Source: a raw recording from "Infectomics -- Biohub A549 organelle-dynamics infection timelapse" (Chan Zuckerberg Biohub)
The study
Live A549 human lung adenocarcinoma cells carrying fluorescent reporters are filmed in 3D on Mantis, a combined label-free and light-sheet microscope, in three conditions: uninfected, dengue virus (MOI 5) and Zika virus (MOI 5), with 81 fields per condition.

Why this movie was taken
It is one field of the uninfected control well (B2; no virus or vehicle added), for comparison with the infected wells. It was not chosen for what it shows and may be uneventful. Left panel: fluorescence, green = CAAX-mScarlet (plasma membrane), magenta = H2B-IFP (nucleus). Right panel: label-free phase of the same field, one plane. No channel reports infection. There are 11 frames, 120 min apart, from 5 h to 25 h after the other wells were infected (taking the archive's 'hours post perturbation' as the first frame); 0.260 µm per pixel. Fluorescence is a projection that may not span the cells' whole depth, reduced in size and shown at gamma 0.7 with fixed contrast; the brightest parts can saturate. Bleaching, drift and focus are uncorrected. Fields of one well can overlap, so they are not independent replicates.

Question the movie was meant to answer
Without virus, how do the shape, position, number, membrane and nuclei of A549 cells behave over these 20 h, as a baseline for the infected wells?

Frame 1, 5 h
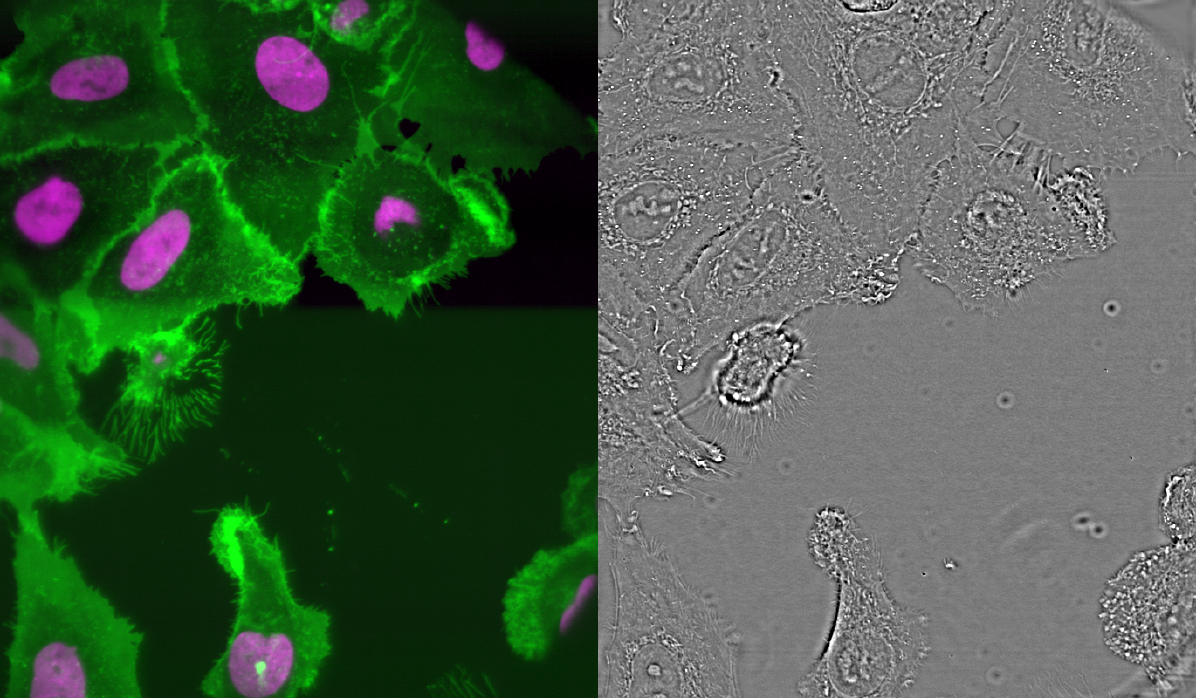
These are A549 cells, epithelial cells from a lung adenocarcinoma that adhere and form contacts but also crawl and divide. Prenylated CAAX-mScarlet marks the plasma membrane and some internal membranes, while H2B-IFP marks chromatin, so together they report protrusion, contact, nuclear shape and division. With no virus added, the next 20 h should show how much cells normally move, round up and multiply, the baseline against which dengue or Zika effects can be judged.

The culture is subconfluent and mostly well spread. A loose sheet shares membrane-rich borders, and its edge cells face bare substrate with ruffles and short spikes. Most nuclei are smooth ovals with visible nucleoli in phase, as expected in interphase. Below the sheet, an elongated cell has a ruffled, membrane-dense end and an indented nucleus with a CAAX focus in the notch, probably Golgi or recycling membrane. Faint membrane specks on the bare substrate may be remnants left by a crawling cell.

The exception is a thick, rounded cell at the sheet edge, ringed by radial fibres that probably still hold it to its former footprint. Mitotic rounding would explain this, but so would detachment or death; its small, blurred H2B signal, perhaps mostly outside the imaged depth, cannot decide.

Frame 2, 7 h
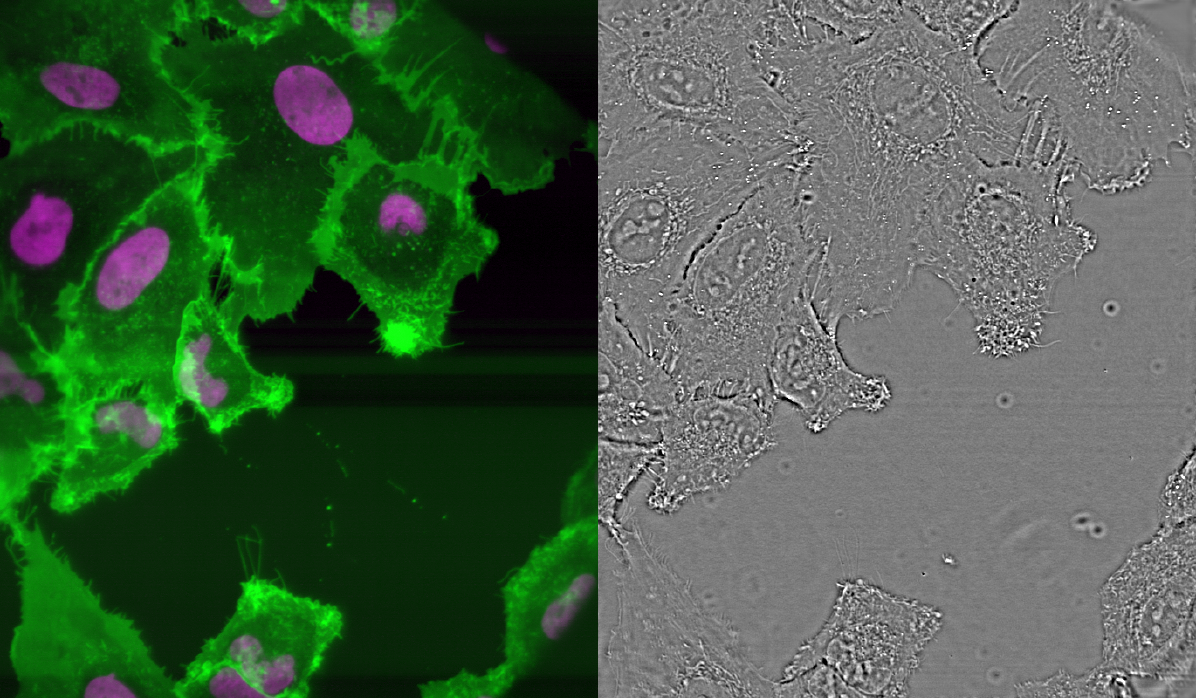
The rounded cell has almost certainly divided. Two small cells now lie where it stood, each with its own nucleus, and both have already respread against the sheet, one with a ruffled protrusion onto bare substrate. This settles the earlier doubt: the rounding was mitotic, and the radial fibres were retraction fibres, which in other adherent cells guide daughters back over the mother's footprint. The daughters' bent, dimmer nuclei overlap CAAX-rich membrane, probably Golgi or recycling membrane reassembling beside them in early G1. Division itself fell between frames.

Motility continues alongside. The notched-nucleus cell at the sheet edge has moved its ruffling front from its side to its free lower end, while its neighbour's lamella fills toward the gap. The elongated cell has withdrawn its membrane-dense end, leaving thin fibres behind. Its chromatin now looks multilobed or double, so either a misshapen nucleus or a recent division is possible. The substrate specks have stayed put, supporting their reading as shed remnants.

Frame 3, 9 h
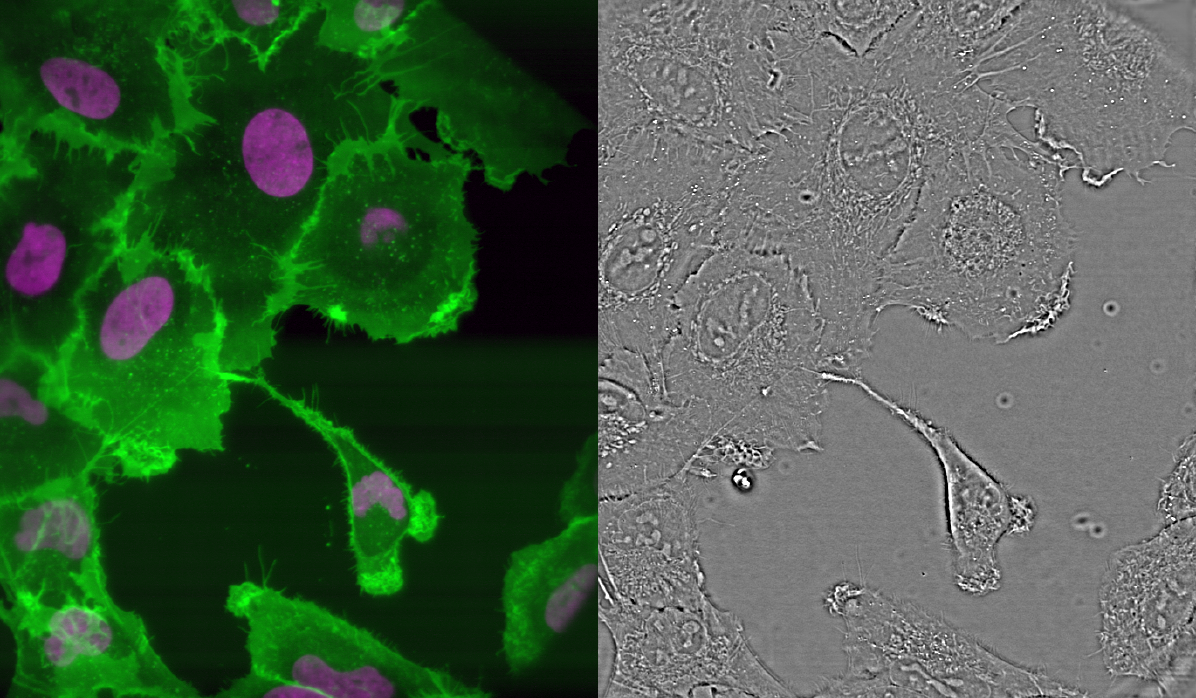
The newborn daughters are separating. One has almost certainly left the sheet and crawled several nuclear widths onto bare substrate, stretching into a migratory shape with ruffles at its far end and on one side. Its rear still reaches the sheet through a long tail, so the front has probably advanced faster than rear adhesions released. A fine CAAX thread continues from the tail across the neighbour's lamella toward the probable sister, which has moved the opposite way. It may be a persisting cytokinetic bridge, but a retraction fibre would look similar.

The neighbour has spread its lamella into the space the daughters vacated, as expected when contact no longer limits protrusion. The notched-nucleus cell has withdrawn its narrow end and now protrudes along a broad, rounded edge. Some substrate specks remain fixed while others lie beneath the migrant's path.

No new division is evident, and the elongated cell's lobed chromatin remains unresolved.

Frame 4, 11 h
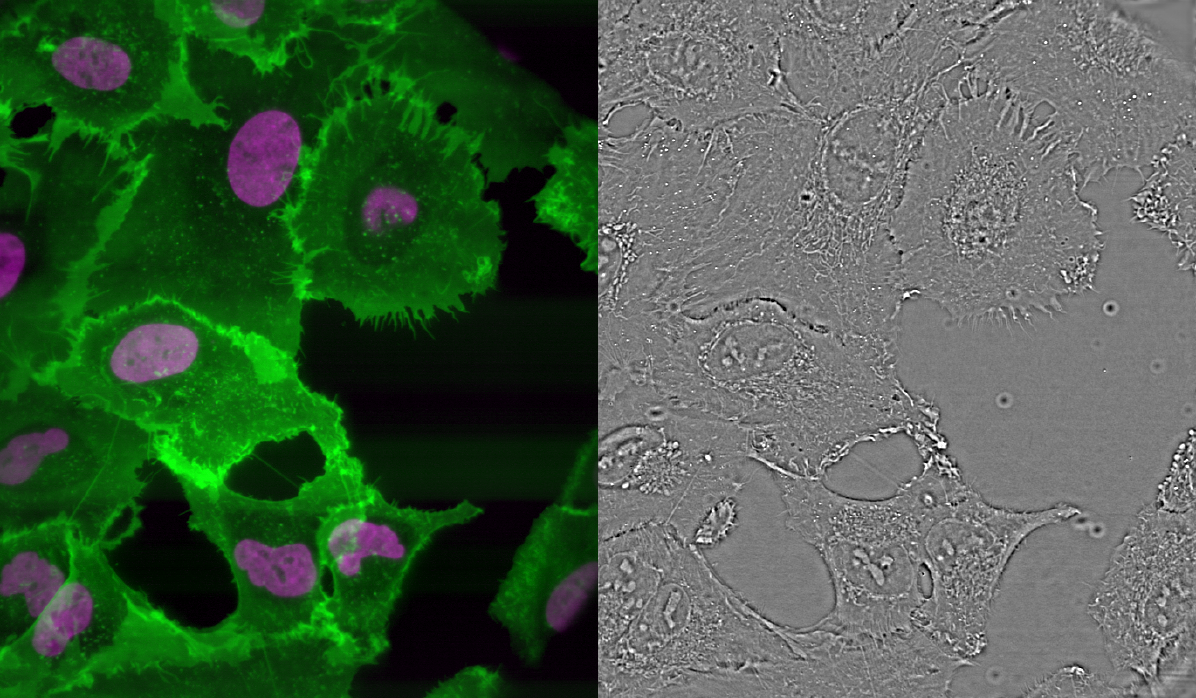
Cells from both sides are bridging the bare gap, joining into a loose network without any visible division. The neighbour with the smooth oval nucleus has stretched its lamella toward the migrant, whose long tail is no longer distinct; it was probably retracted or absorbed into the new contact. From below, the cell with lobed chromatin has probably moved up beside the migrant. Their CAAX-rich borders now meet and enclose pockets of uncovered substrate, suggesting that protrusion and adhesion are outpacing full coverage. A fine thread crosses one pocket; retraction fibre or bridge remnant remains undecided.

The lobed chromatin now reads as one notched nucleus, favouring an irregular nucleus over a recent division. The migrant's nucleus is also strongly bent beside dense CAAX signal, perhaps deformed by crowded membranes or cytoskeletal tension.

The notched-nucleus cell has spread into a rounder outline, but its lower edge has pulled back, leaving short spikes that are probably retraction fibres. At the far side of the gap, a ruffling cell is entering.

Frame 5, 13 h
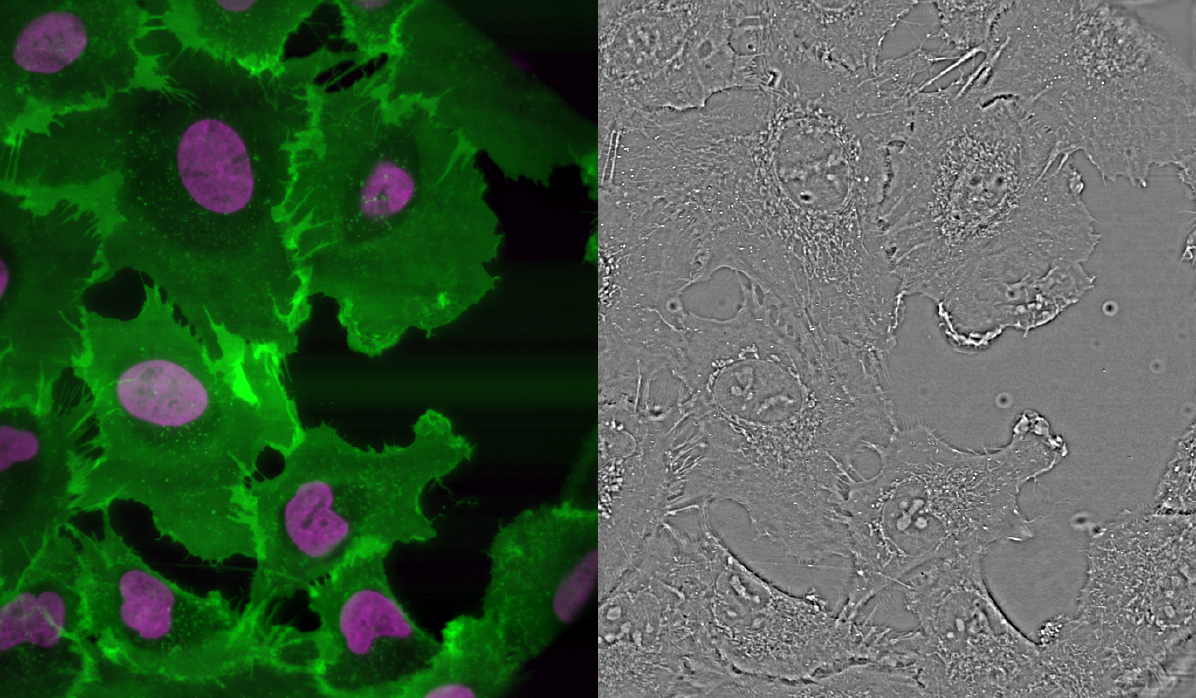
The sheet is closing its gaps by spreading and rearranging, while tension reopens others. The smooth-oval-nucleus cell has pushed its lamella down over most of the enclosed pocket, leaving one small round hole, but has withdrawn from its upper neighbours. Spiky, perforated borders there suggest that actomyosin tension is pulling on sites that still adhere.

The two cells it met have changed places relative to each other. The upper one now carries a ruffling arm into open space; its notched nucleus and nucleoli suggest it is the former lobed-chromatin cell, rotated, with the migrant below, though two-hour sampling leaves identities uncertain. Both nuclei remain indented, favouring lasting irregularity over a passing squeeze.

The notched-nucleus cell at the sheet edge has reversed again: ruffled lobes replace its lower spikes, while taut fibres and new gaps appear behind it. The far-side cell has spread inward below, whereas the ruffling cell above it has largely withdrawn. No mitotic rounding is visible.

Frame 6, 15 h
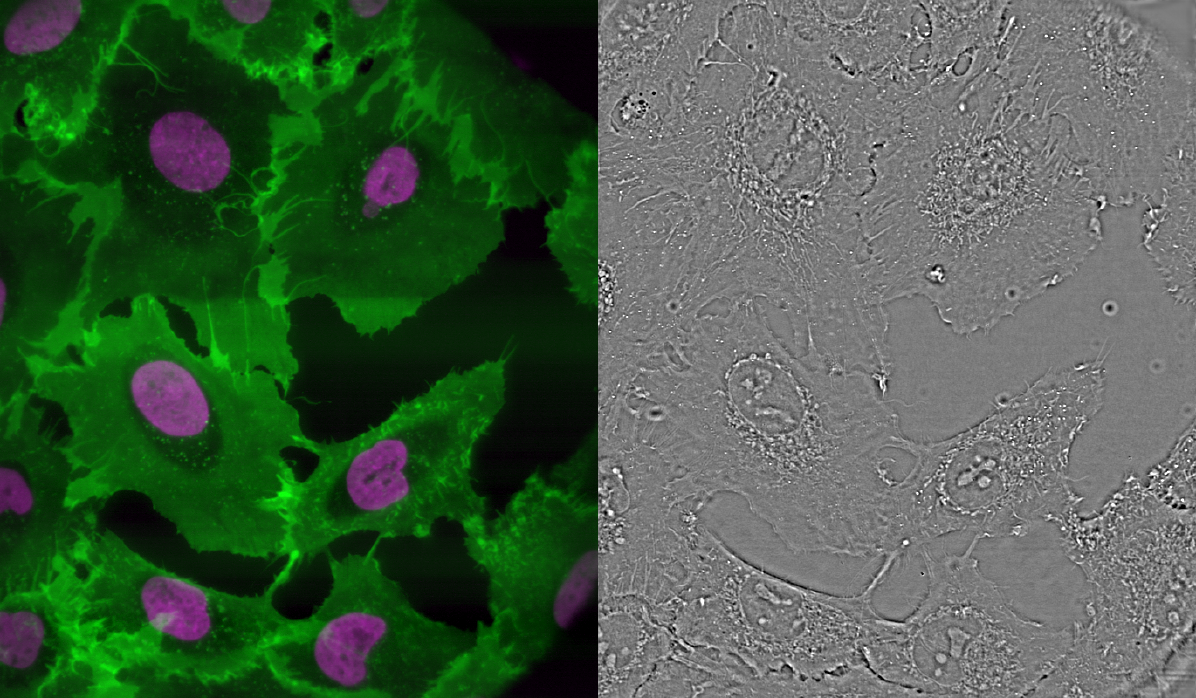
The lobed-nucleus cell is crawling into the open space, its nucleus advancing by about its own length. It has replaced its ruffling arm with a tapered front tipped by fine spikes, either exploratory filopodia or fibres left by a small retraction. It still adheres to the smooth-oval-nucleus cell around the small hole, but it has separated from the cell below except for thin strands, opening new gaps. On its other flank it now meets the far-side cell, so contacts are being exchanged rather than simply gained.

The notched-nucleus cell at the sheet edge has lost its ruffles and drawn its tip back about 5 µm, leaving a flat, finely toothed lamella. The brighter band at its tip follows an imaging step, not membrane enrichment. The fibrous gaps behind it have largely closed, probably by renewed spreading. Its nucleus has lost its notch and now reads as an oval, with about twice the H2B area of 5 h. The nucleus may be growing and flattening as the cell spreads, or more of it may have entered the imaged depth. The small, dim, round H2B body now lying at one pole is not new: it has been with this nucleus since at least 7 h, when it sat in the notch. It may be a bleb or a micronucleus, both common in cancer cells and here seen without virus.

No division is visible.

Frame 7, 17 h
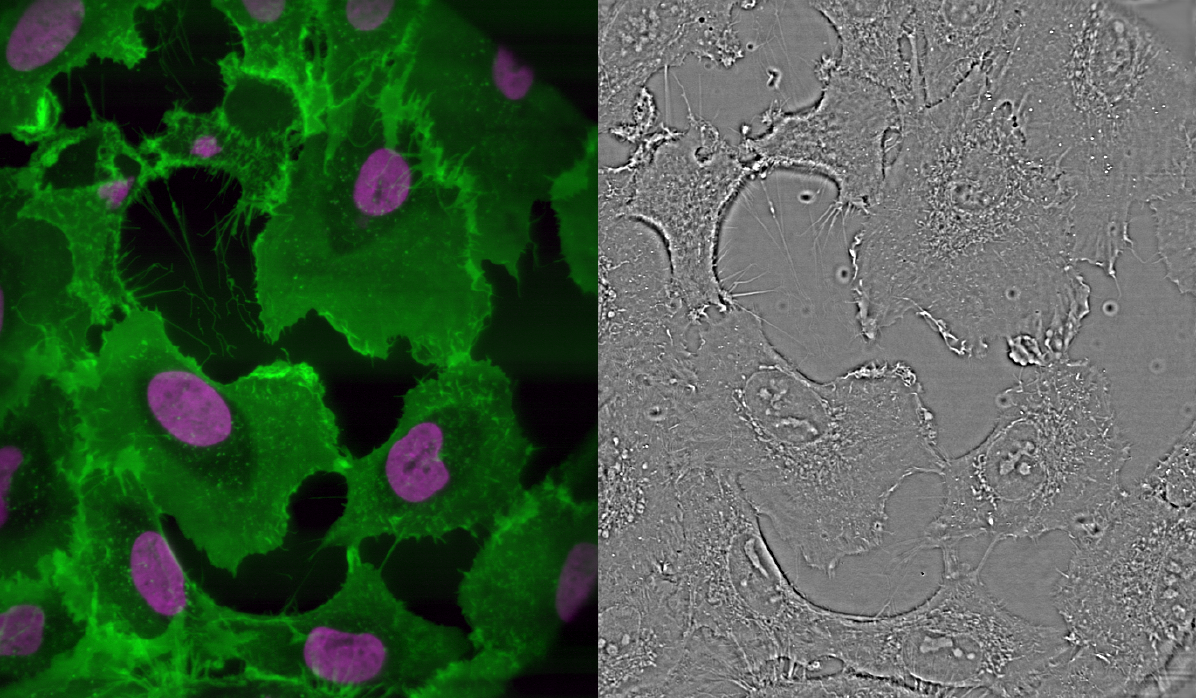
The large cell in the upper sheet has very probably divided, the second division here and again missed between samples. Its broad lamella and single oval nucleus are gone. In their place, two narrow, thick-edged cells, each with a small H2B mass, lie apart across its former footprint. Branched CAAX fibres still cross the bared substrate, probably retraction fibres left as the mother rounded. The daughters have adhered and begun respreading, arguing against death; their very small H2B signals may reflect compact early-G1 chromatin or nuclei partly outside the imaged depth.

Neighbours protrude as the mother withdraws. The smooth-oval-nucleus cell sends a new ruffled lobe into the gap, and the sheet-edge cell advances until its ruffles meet the lobed-nucleus cell. The latter has exchanged its tapered front for a broader edge, while its nucleus keeps its notch and CAAX focus. Its shared hole with the smooth-oval-nucleus cell has widened. The sheet-edge cell's small H2B body persists, faintly.

Without virus, then, one division can abruptly open a large gap.

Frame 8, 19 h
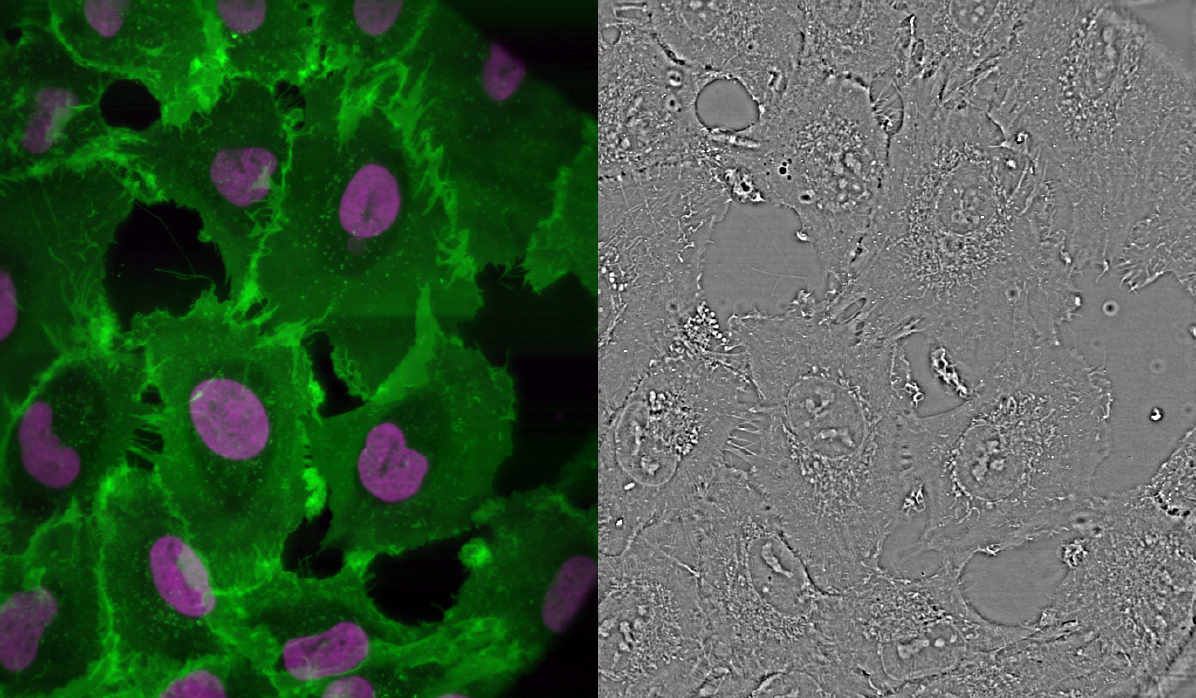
The sheet is now repairing the opening left by division. Both probable daughters have spread widely since 17 h, and their nuclei are larger: one has refilled much of the space beside the sheet-edge cell, while the likely sister has moved to the opposite side. This strengthens the case for division over death, and fits postmitotic nuclear growth and re-adhesion. Bent or uneven nuclei overlain by CAAX signal recall the first daughter pair. A few CAAX fibres remain in the smaller gap.

The smooth-oval-nucleus cell has advanced on several sides, covering nearly all the crescent-shaped gap below it. Its flank facing the lobed-nucleus cell has become a membrane-dense contact, probably colliding ruffles, and their shared hole has narrowed. On the other flank, parallel strands bridge small openings to a cell with a bent nucleus, so adhesions there are probably under tension. A CAAX patch across part of the nucleus below may be overlapping lamella.

The sheet-edge cell has joined the lobed-nucleus cell over a longer contact and retains its small H2B body. No new mitotic rounding is visible.

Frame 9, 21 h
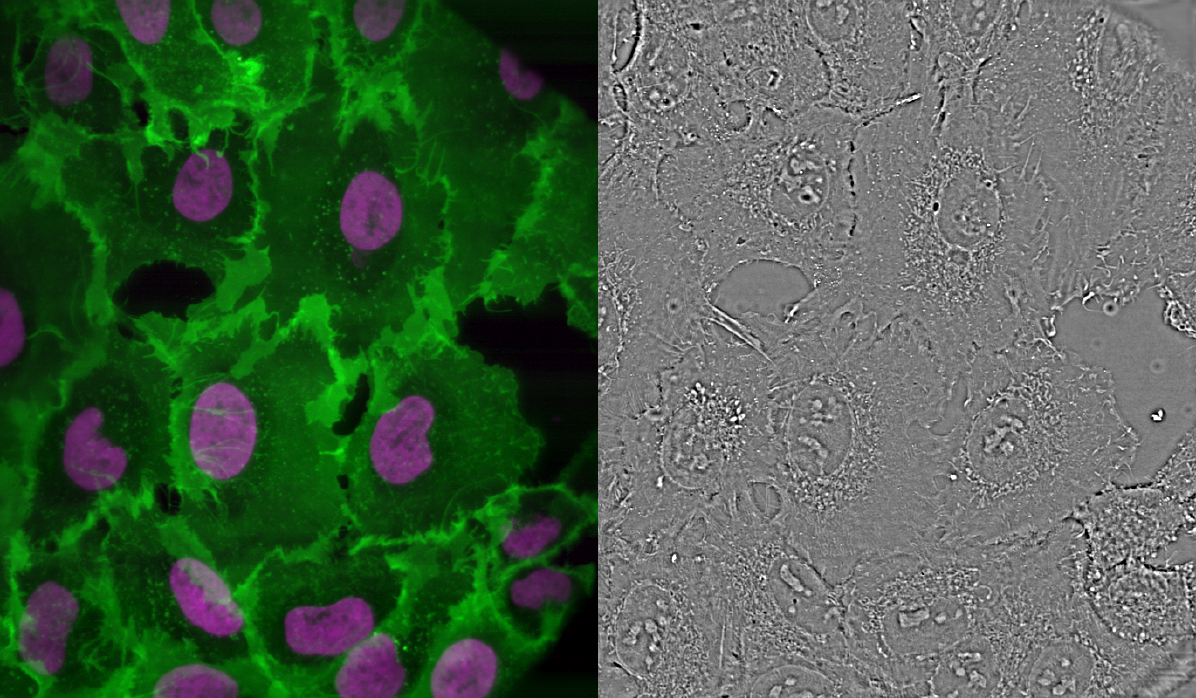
The far-side cell has probably divided, the third division here and again missed between samples. Where its single oval nucleus lay at the field edge, two small, thick cells now sit side by side, each with a small, bent nucleus. Their compact bodies and thick, membrane-rich borders fit early respreading, though arrival from outside the field remains possible.

Meanwhile the sheet has almost sealed itself. Lamellae have covered both openings beneath the lobed-nucleus cell, and the slit it shares with the smooth-oval-nucleus cell has narrowed. The gap left by the second division has shrunk as its daughter and the smooth-oval cell converge. Broad CAAX-rich patches with sharp edges along these contacts are probably overlapping lamellae, so cells seem to slide over one another before any border settles.

That daughter's nucleus is now a regular oval, as expected after postmitotic recovery. Fine CAAX lines cross the smooth-oval nucleus, probably membrane folds or overlying fibres. The sheet-edge cell's small H2B body persists.

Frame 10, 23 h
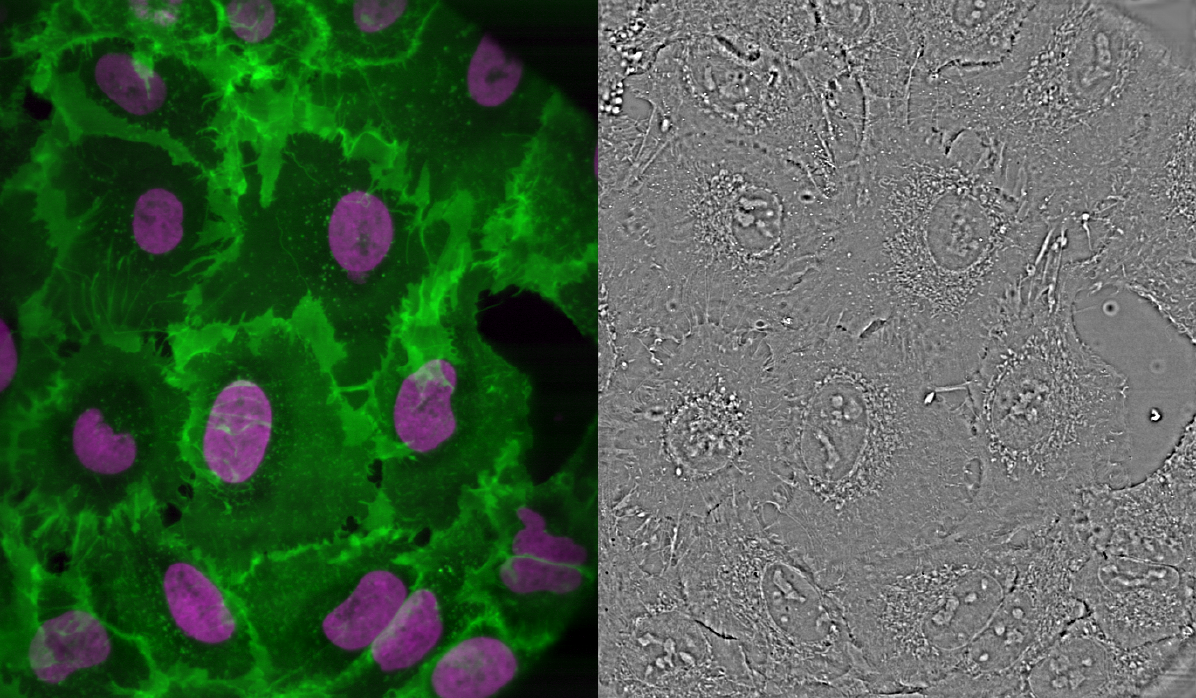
The sheet has now closed the main openings that division and tension made, leaving only pinholes at a few junctions. The daughter from the second division has led this: its nucleus has moved by most of its own length toward the former gap, and its lamella covers the space, marked with fine parallel CAAX lines that are probably retraction fibres or membrane folds at the new contact. The slit between the smooth-oval and lobed-nucleus cells has also shut, with one membrane strand still spanning their border.

Broader CAAX-rich flaps line many contacts, and one reaches over the lobed nucleus, supporting overlapping lamellae. Protrusion thus continues after gaps close, as though contact inhibition is incomplete. The free edge beside the lobed-nucleus cell has advanced little.

The far-side pair has flattened and both nuclei have enlarged, strengthening the case for division; the CAAX line crossing them is probably their shared border. The sheet-edge cell's small H2B body now abuts its nucleus, which fits a bleb or closely apposed micronucleus. No mitotic rounding is visible.

